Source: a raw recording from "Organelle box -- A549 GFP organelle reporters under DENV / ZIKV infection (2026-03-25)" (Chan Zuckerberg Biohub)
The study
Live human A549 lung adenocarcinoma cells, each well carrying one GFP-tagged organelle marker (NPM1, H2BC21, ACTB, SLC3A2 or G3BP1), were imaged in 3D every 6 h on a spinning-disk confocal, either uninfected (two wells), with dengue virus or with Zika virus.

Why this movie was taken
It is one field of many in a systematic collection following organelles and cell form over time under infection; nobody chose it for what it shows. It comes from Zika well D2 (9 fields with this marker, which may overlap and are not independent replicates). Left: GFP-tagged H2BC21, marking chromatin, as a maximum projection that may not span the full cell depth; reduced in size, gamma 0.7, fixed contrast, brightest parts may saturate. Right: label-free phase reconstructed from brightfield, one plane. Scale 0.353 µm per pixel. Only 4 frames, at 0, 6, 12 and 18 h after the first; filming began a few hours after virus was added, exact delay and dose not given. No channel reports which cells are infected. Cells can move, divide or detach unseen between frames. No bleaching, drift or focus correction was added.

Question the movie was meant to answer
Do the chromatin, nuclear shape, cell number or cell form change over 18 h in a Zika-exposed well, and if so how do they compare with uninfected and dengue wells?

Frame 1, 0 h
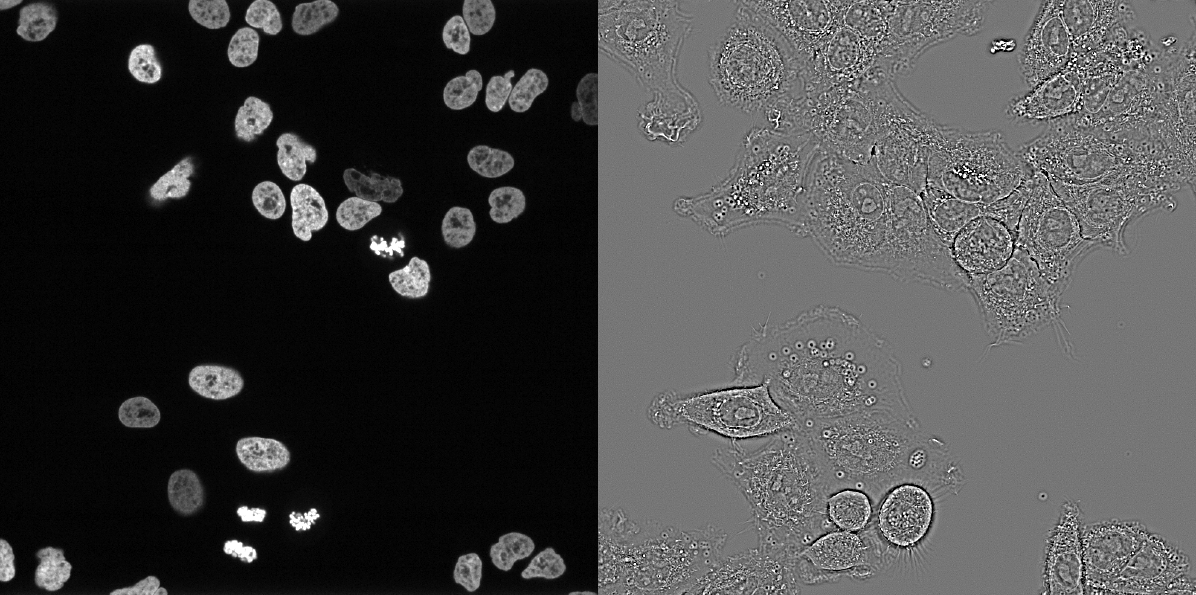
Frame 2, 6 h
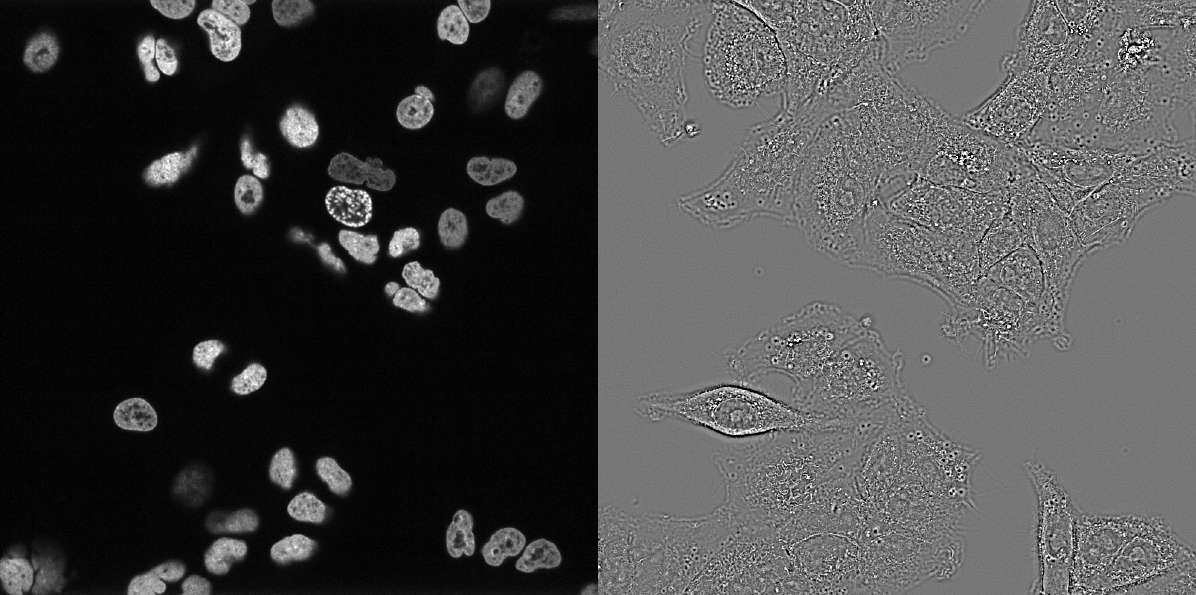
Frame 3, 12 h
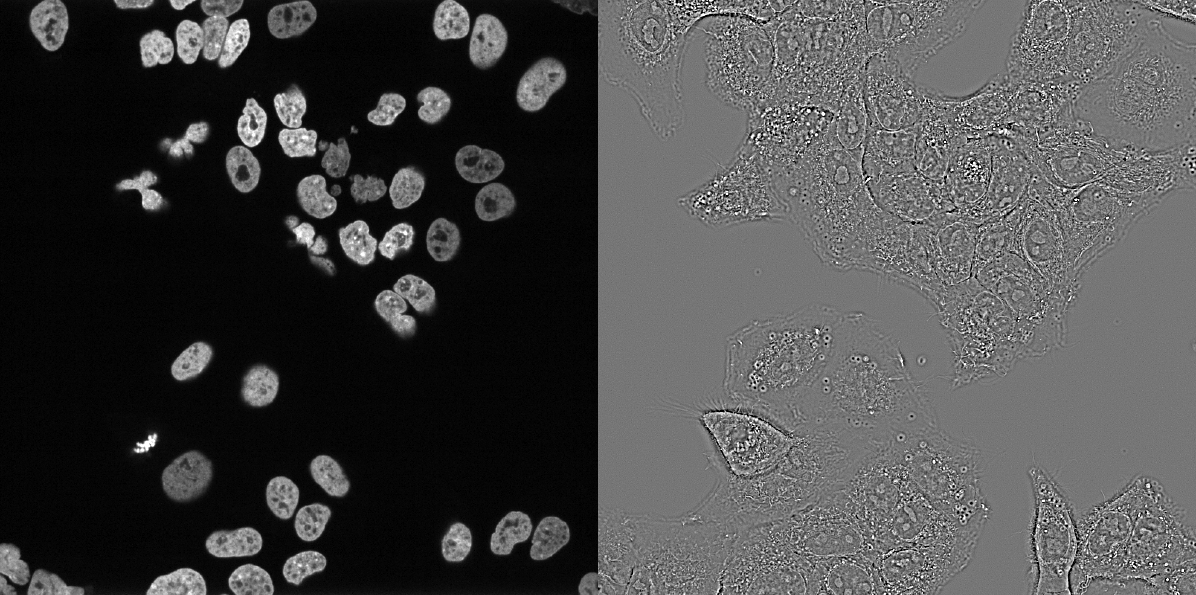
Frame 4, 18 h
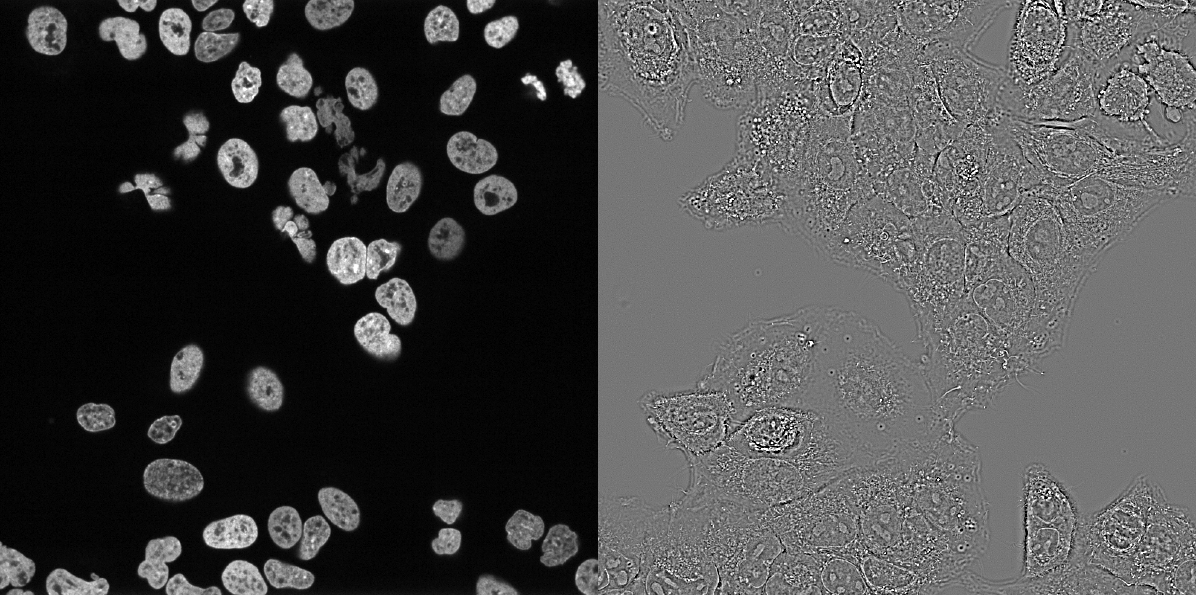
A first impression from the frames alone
Probable sister nuclei are misshapen as matched pairs, and their mothers were already abnormal. Seen: the dim crumpled nucleus is replaced by two nuclei that are both dim and ragged, and the tailed nucleus in a granule-rich cell by two nuclei that are both multilobed. Most other nuclei nearby are smooth. Inference: the deforming condition may be inherited through division (a lamina defect, cytoplasmic granules, infected ER or an abnormal karyotype) rather than arising independently in each cell. A single bad mitosis that affects both daughters is the main alternative, but it would not explain the mothers' odd shapes. Descent is inferred across 6 h gaps.

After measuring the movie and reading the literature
Probable sister nuclei are often misshapen together
In 10 of 16 hand-picked probable sister pairs of lung-cancer nuclei both sisters were at least mildly misshapen, with or without virus and in 4 of 10 cases after a smooth mother, so the odd shape need not be inherited, although its cause was not tested.

What goes against or limits my reading comes first. The cause of the odd shapes was not tested: there is no lamina, karyotype or viral marker, and division falls in 6 h gaps. In neither highlighted lineage was mitosis caught. All 3 mothers I scored as misshapen had two misshapen daughters, against 4 of 10 smooth mothers (p about 0.12 by hand). Two of the three are the very cases that prompted the claim, so inheritance is neither shown nor excluded.

The pairs themselves are real. In the Zika field a dim, indented nucleus becomes, by 12 h, two dim ragged nuclei, and a tailed nucleus in a granule-rich cell becomes two multilobed nuclei in two granule-rich cells. They are less solid than their nearest neighbours (0.74-0.92 against 0.95-0.98). The dim mother is truly misshapen; the other's tail is partly a blurred edge that focus or limited depth could produce.

Among 16 hand-picked probable sister pairs in six movies, 10 had both sisters below solidity 0.95, and sisters differed less than shuffled pairs (0.034 against 0.062, p=0.004; without the index pairs 0.032 against 0.048, p=0.007). I chose pairs by eye, partly for likeness, and only about nine had a division figure at the site, so this is inflated. Mother and daughter solidity did not correlate (rho 0.13, n=13), too few cells to show absence.

Smooth mothers can have misshapen pairs: two mild examples with mitosis seen (uninfected2_8_a, DENV_a) and two stronger ones without (DENV_b, uninfected2_8_b). So an abnormal mother is not needed. Nor is virus: such pairs occur in 3 of 3 uninfected movies from two wells. Pairs as severe as the dim one were rarer: two Zika, one dengue, one uninfected, so an effect of infection on severity is untested.

Two uninfected lineages side by side show both outcomes. A lobed nucleus passes through a tidy metaphase plate and gives two daughters still lobed or ragged at 18 h. Its neighbour gives a pair strongly lobed just after division and nearly smooth six hours later.

My best inference, about 0.6, is that sisters share one mitotic exit and one age, sometimes with poor envelope reassembly or missegregation. Inheritance stays at 0.2. Granules in the dim nucleus's concavity may contribute.

The record reports no shape analysis. The nearest paper I opened, PMC7072206, ties daughter nuclear shape to faulty mitotic exit under TPX2 excess; PMC6548778 and PMC13761373 point the same way. What remains is an unblinded hint of sister likeness in A549. Tracking every 5-10 min with blind scoring of mothers and sisters, then lamin staining, would decide.

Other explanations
(1) Condition passed from mother (lamina, karyotype): for it, 3 of 3 misshapen mothers with two misshapen daughters, including uninfected1_4 (mother 0.935, tidy metaphase plate, daughters 0.94 and 0.91 and still lobed or ragged at 18 h). Against it, 4 of 10 smooth mothers with such pairs and no correlation. Not excluded; about 0.2. (2) Infection: pairs occur in all 3 uninfected movies (2 wells), so virus is not required; but of the four most severe pairs, two are Zika, one dengue and one uninfected, so an effect on severity is untested. Rough counts below 0.90 at 6-18 h overlap: Zika 4-8 of 33-64, uninfected 0-6 of 22-41, dengue 4-6 of 40-56 per frame; oversegmentation undercounts lobed nuclei. About 0.05. (3) Indentation by perinuclear granules: granules sit in the concavity of the dim nucleus and later of a daughter, and both tailed-pair cells are granule-rich. Seen in these 2 lineages, not measured elsewhere; about 0.1. (4) Cell death: the dim pair grows more ragged but shows no bright condensation by 18 h; about 0.05 for that pair. (5) Focus or projection: contributes to the tail and to blurred pairs, not the main cause of sharp lobes.

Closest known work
Nearest opened: PMC7072206 (passages read): TPX2 excess in RPE-1 disturbs mitotic exit and lamin B1 reassembly, giving doughnut-shaped daughter nuclei; same idea of shape set at mitotic exit, differs by overexpression, cell type and shape. PMC6548778 (passages read): peroxide in mitosis disrupts envelope reassembly and alters nuclear shape in HeLa; no sister-pair comparison in the passages read. PMC13761373 (abstract passage read): blebs typically form within 12 h of mitotic exit and many need mitosis for reabsorption; blebs, not lobes. PMC13672370 (passages read): mitotic slippage gives deformed tetraploid nuclei; here two nuclei follow one. PMC2222239 (passages read): yeast envelope elaborations not inherited; closed mitosis. PMC5180086 (listed in a check, not opened): Zika and abnormal mitosis in neural progenitors. PMC10322708 (listed, not opened): heritable transcriptional defects from micronuclei and bridges, not shape. Left as new: only the sister likeness of nuclear shape in unperturbed A549, which I did not find in print in limited searches and which is not tested blind here.

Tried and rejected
The automatic mitosis gallery gave 46 hits, many of them bright interphase nuclei, and was unreadable; replaced by a hand-selected one. Segmentation splits multilobed nuclei, so lobes were merged by hand for pairs and field counts are rough. Integrated GFP rejected as a test of descent. Rival descent, that the multilobed pair is the tailed nucleus plus its lobed neighbour at (253,159): that neighbour has a plausible successor at (251,123), and phase shows two granule-rich cells where one stood, so division is favoured but not proven. Not run: blind scoring, within-field shuffling, sister test restricted to pairs with mitosis seen, granule load against shape.

